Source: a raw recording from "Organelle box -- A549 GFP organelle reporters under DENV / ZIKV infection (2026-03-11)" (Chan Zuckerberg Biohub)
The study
Live A549 human lung adenocarcinoma cells, each well carrying one GFP-tagged organelle marker, were imaged in 3D every 6 h on a spinning-disk confocal in four conditions: two uninfected replicate wells, a dengue-virus well and a Zika-virus well. With this marker there are 9 dengue fields (C1), 9 Zika fields (D1) and 18 uninfected fields (A1, B1).

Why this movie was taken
It is one field of the dengue well C1, from a collection made to follow organelle reporters during infection; it was not chosen for what it shows. Left: GFP-tagged MAP1LC3B, a marker for autophagosomes, as a maximum projection that may not span the whole cell depth (gamma 0.7, fixed contrast, brightest parts may saturate). Right: label-free phase of the same field, one plane. No channel reports which cells are infected. 0.353 µm per pixel. Four frames, at 0, 6, 12 and 18 h after the first; filming began a few hours after virus was added (exact time and dose not given). Cells can move, divide or detach unseen between frames. No correction for bleaching, drift or focus was added. Fields of one well may overlap and are not independent replicates.

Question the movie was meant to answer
Do the distribution and brightness of the LC3B reporter, and the number and shape of the cells, change over 18 h in a dengue-infected well, and if so how?

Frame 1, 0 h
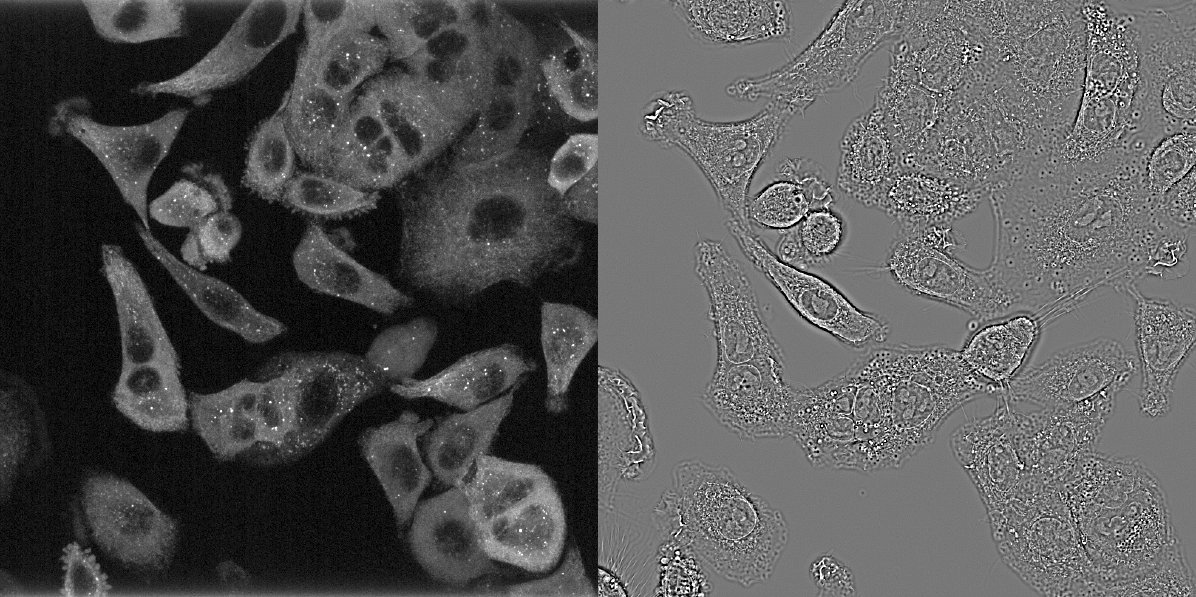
These A549 lung carcinoma cells carry GFP-LC3B, which is shared between two pools: unconjugated LC3 dispersed in the cytosol, and LC3 attached to phosphatidylethanolamine on autophagosome membranes, which appears as puncta. Normally autophagosomes enclose cytoplasm and fuse with lysosomes, so the number of puncta reflects the balance between formation and clearance, and more puncta alone cannot tell induction from a block. Dengue virus replicates on remodelled ER membranes. In other work it stimulated lipid-droplet breakdown by autophagy (PMC8175637), and in A549 cells it raised LC3 puncta, mainly through blocked degradation (PMC8540618). The experiment asks whether that balance, and the cells' number and shape, shift over 18 h.

At this first time point, a few hours after virus addition, most of the reporter is still diffuse in the cytoplasm and dimmer in the nuclei, with small scattered puncta in most cells, consistent with modest autophagosome turnover. Cells differ in brightness and puncta number, probably partly through uneven reporter expression and thickness. Most are attached, either spindle-shaped or spread in patches, and some hold two or more nuclei. One rounded cell at mid-field is held by retraction fibres and shows no nuclear shadow, so it is probably in mitosis, with its nuclear envelope open. A small rounded cluster could be stressed, dividing or loosely attached, and a blebbed, refractile cell at the lower edge is probably already dying. Nothing here identifies infected cells, and this is not a pre-infection baseline.

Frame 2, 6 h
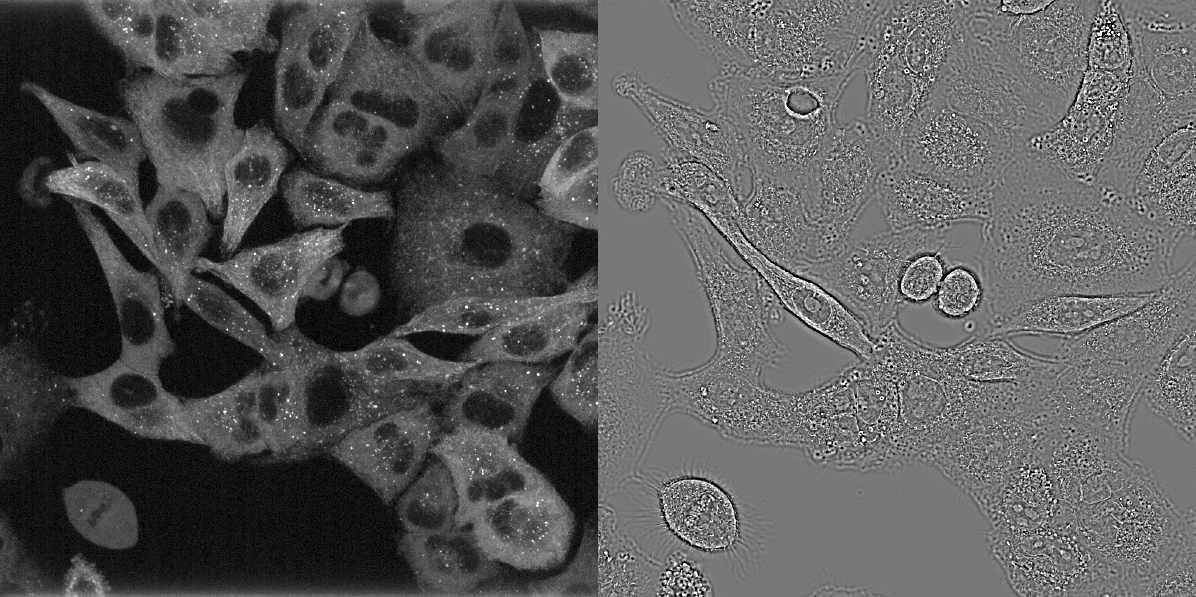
The population is still spreading, with no sign of widespread virus-induced death. Adherent cells fill more of the gaps, raising reporter-positive cover from about 55% to 67% of the field, probably through migration, spreading and division. The lobed cluster is gone from its place; its cells may have flattened or moved away.

A spread cell near the lower left has probably become the lemon-shaped mitotic cell now there: reporter is excluded from a central bar, as expected of a metaphase plate, and retraction fibres hold the cell to the substrate. Its LC3B is almost entirely diffuse, fitting evidence that autophagosome formation is repressed in mitosis (PMC7138195). Two rounded neighbours at mid-field may be new daughters, though loose cells remain possible.

A flat cell at the upper left now carries one large compartment against its nucleus, about 13 by 10 µm, which excludes LC3B and has a smooth, sharp phase border. It is probably a fluid-filled vacuole; its origin is unknown.

Several interphase cells, including spindle-shaped ones, show more distinct LC3B puncta, while others remain mostly diffuse. Bright puncta per cell area are up by about a sixth, so autophagosome numbers may be rising modestly, through faster formation or slower clearance, but flattening could also sharpen puncta. Nothing ties this to dengue.

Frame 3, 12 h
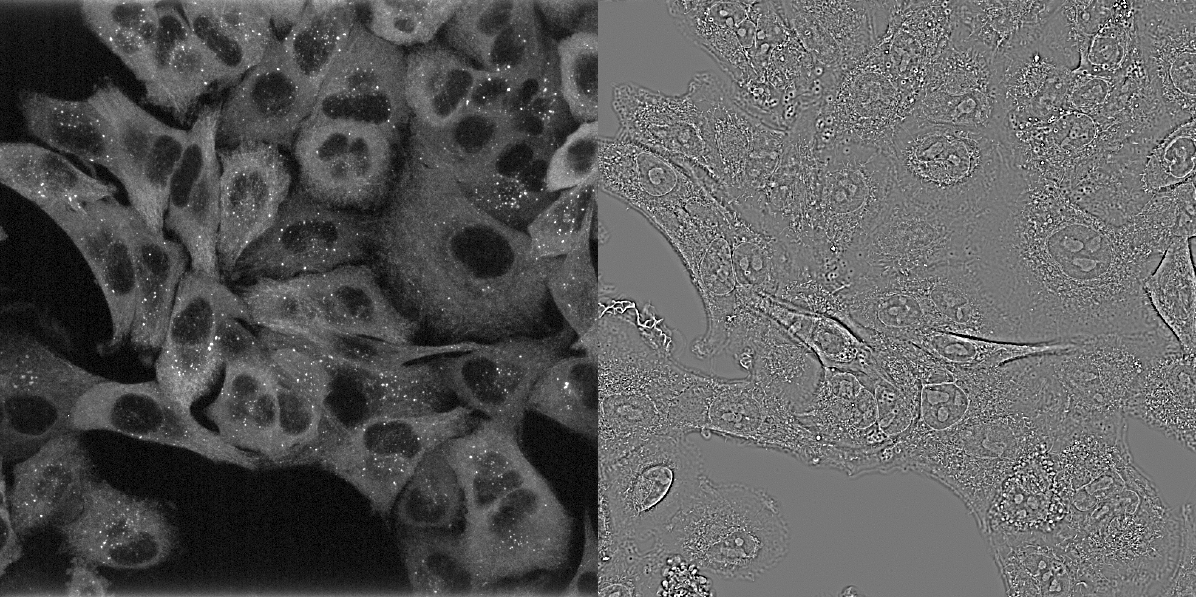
The cells keep closing gaps and making contacts, with no widespread rounding or loss that would suggest virus-induced killing. At the lower left, the metaphase-like cell has probably divided: two flattened cells now sit near its place, both with LC3B puncta. If they are its daughters, autophagosomes have reappeared after mitosis, as expected when autophagy resumes. The mid-field rounded pair is gone, and spread cells cover the site. They may have flattened as daughters do, or detached unseen.

Puncta are unevenly distributed. Some cells now hold brighter puncta gathered beside the nucleus, notably in the central patch and at the upper right, while the large flat cell at right stays mostly diffuse. Autophagosomes commonly travel along microtubules toward perinuclear lysosomes, so this clustering could reflect delivery or slowed clearance. Several formerly bright spindle cells look dimmer, probably because spreading thins the cytosol, although bleaching or reporter loss is possible. Neither change can be assigned to dengue without infection labelling and the uninfected wells.

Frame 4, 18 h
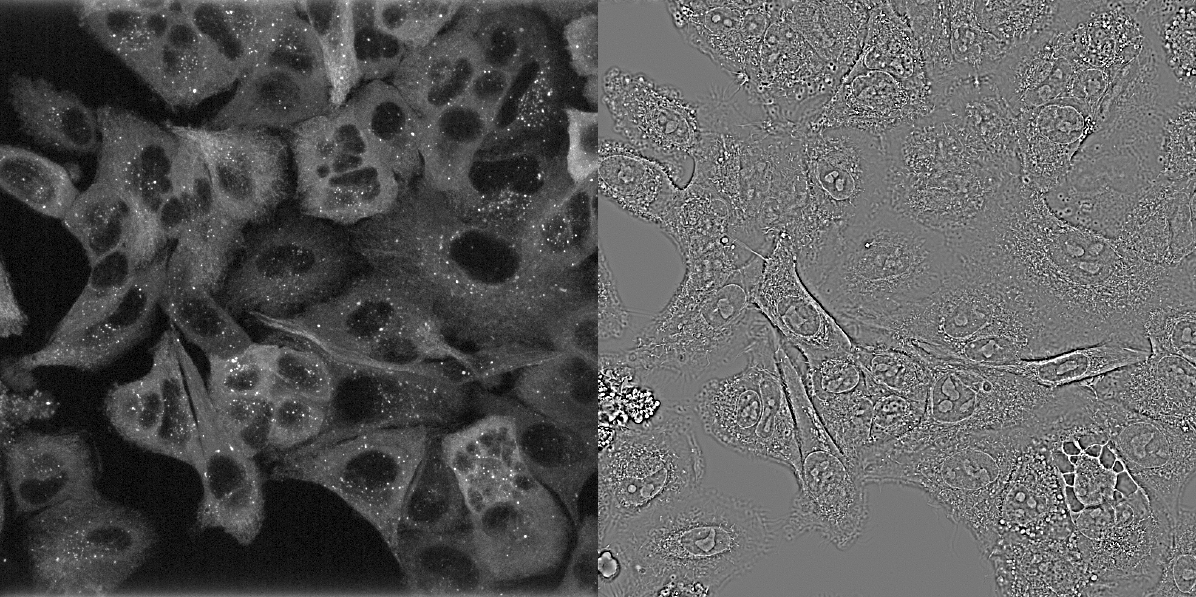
The population is rearranging and has stopped gaining ground, with cells covering about the same share of the field as at 12 h. At the lower left, the elongated cell that bridged two patches is no longer in place, and a spindle-shaped cell now reaches down into the reopened gap. This fits A549 motility, though cell identities are uncertain after 6 h. The dim spread cell that joined this bridge at the left edge is also gone. A granular, refractile body with punctate signal lies where it was, probably that cell dying or debris that landed there; puncta in it need not be autophagosomes. Most cells remain flat and attached.

LC3B puncta remain mixed: compact central cells carry bright groups near their nuclei, while the large flat cell stays mostly diffuse. Bright puncta per cell area have barely changed, so there is no uniform shift.

The main new event is at lower right, where one end of a cell with lobed nuclei has filled with angular, reporter-excluding compartments ringing a granular, puncta-bearing centre. Their sharp phase borders and lack of nucleoli favour vacuolation over nuclear fragmentation. The reporter is brighter around them but not in the rest of the cell, so cytoplasm may be squeezed between vacuoles, or a second cell may lie on top. A nucleus remains beside them. In the upper middle, the multilobed nuclear compartments resemble those seen there before, so they are not evidence of new nuclear damage. Whether dengue contributes needs infection labelling.

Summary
LC3B cycles between a diffuse cytosolic pool and a lipid-bound pool on autophagosomes, seen as puncta. Puncta number reflects formation minus lysosomal clearance. At 0 h, already hours after virus addition, most reporter was diffuse, with scattered puncta in most cells, and cells formed patches with open gaps. By 6 h the cells had spread and made more contacts, several showed more distinct puncta, and one held a large vacuole beside its nucleus. A metaphase-like cell held almost entirely diffuse reporter. At 12 h two flat, puncta-bearing cells lay near its place, probably its daughters with autophagosomes restored. Some cells then carried bright puncta beside their nuclei, possibly reflecting transport toward lysosomes or slowed clearance, while the large flat cell stayed mostly diffuse. At 18 h this mixture persisted and spreading had stalled. One lower-right cell was heavily vacuolated at one end, and a granular body, probably a dying cell or debris, lay where a spread cell had been. Most cells remained attached, without widespread death.

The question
The movie answers partly. LC3B distribution changes modestly: bright puncta per cell area rise by about a sixth from 0 to 6 h and then hold, some gathering near nuclei. In three uninfected fields the same measure fell by 30 to 49% over 18 h, and in two other dengue fields by 12 and 18%. That would fit slowed clearance, which dengue causes in A549 cells in other work (PMC8540618), but these are few fields and one dengue well, so it is only a lead. Typical reporter brightness falls about 15%, probably partly through spreading or bleaching. Cell cover rises from 55% to 77% by 12 h and is 79% at 18 h. Both other dengue fields also level off after 12 h, while the uninfected fields gain another 6 to 7 points. More cells are probably present, but they were not counted, and migration and division cannot be separated at 6 h intervals. Dengue is not established as a cause, because infected cells are unmarked.

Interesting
The lower-right cell's packed, reporter-excluding compartments appear only at 18 h and are probably vacuoles. Another dengue field also holds cells with similar compartments at 18 h, and none were seen in three uninfected fields. Zika virus causes ER vacuolation with paraptosis-like death in other cells (PMC9555206), so a viral effect is plausible but unproven. ER and lysosome dyes plus dengue NS3 or dsRNA staining would test it.

Several cells have multiple or lobed nuclei from 0 h onward, and so do cells in uninfected fields, so this is probably a property of the culture. Failed cytokinesis or fusion could produce them. Frequent imaging with a histone marker would test this.

The large flat cell's nucleus darkens from about 0.5 to 0.2 of its cytoplasm, while typical nuclei here stay near a third, as in uninfected fields. A relative of LC3 leaves nuclei when autophagy is induced in silkworm (PMC8166822), but flattening or focus is as likely in one cell. Full stacks with free GFP would help; bafilomycin would separately test autophagic flux.

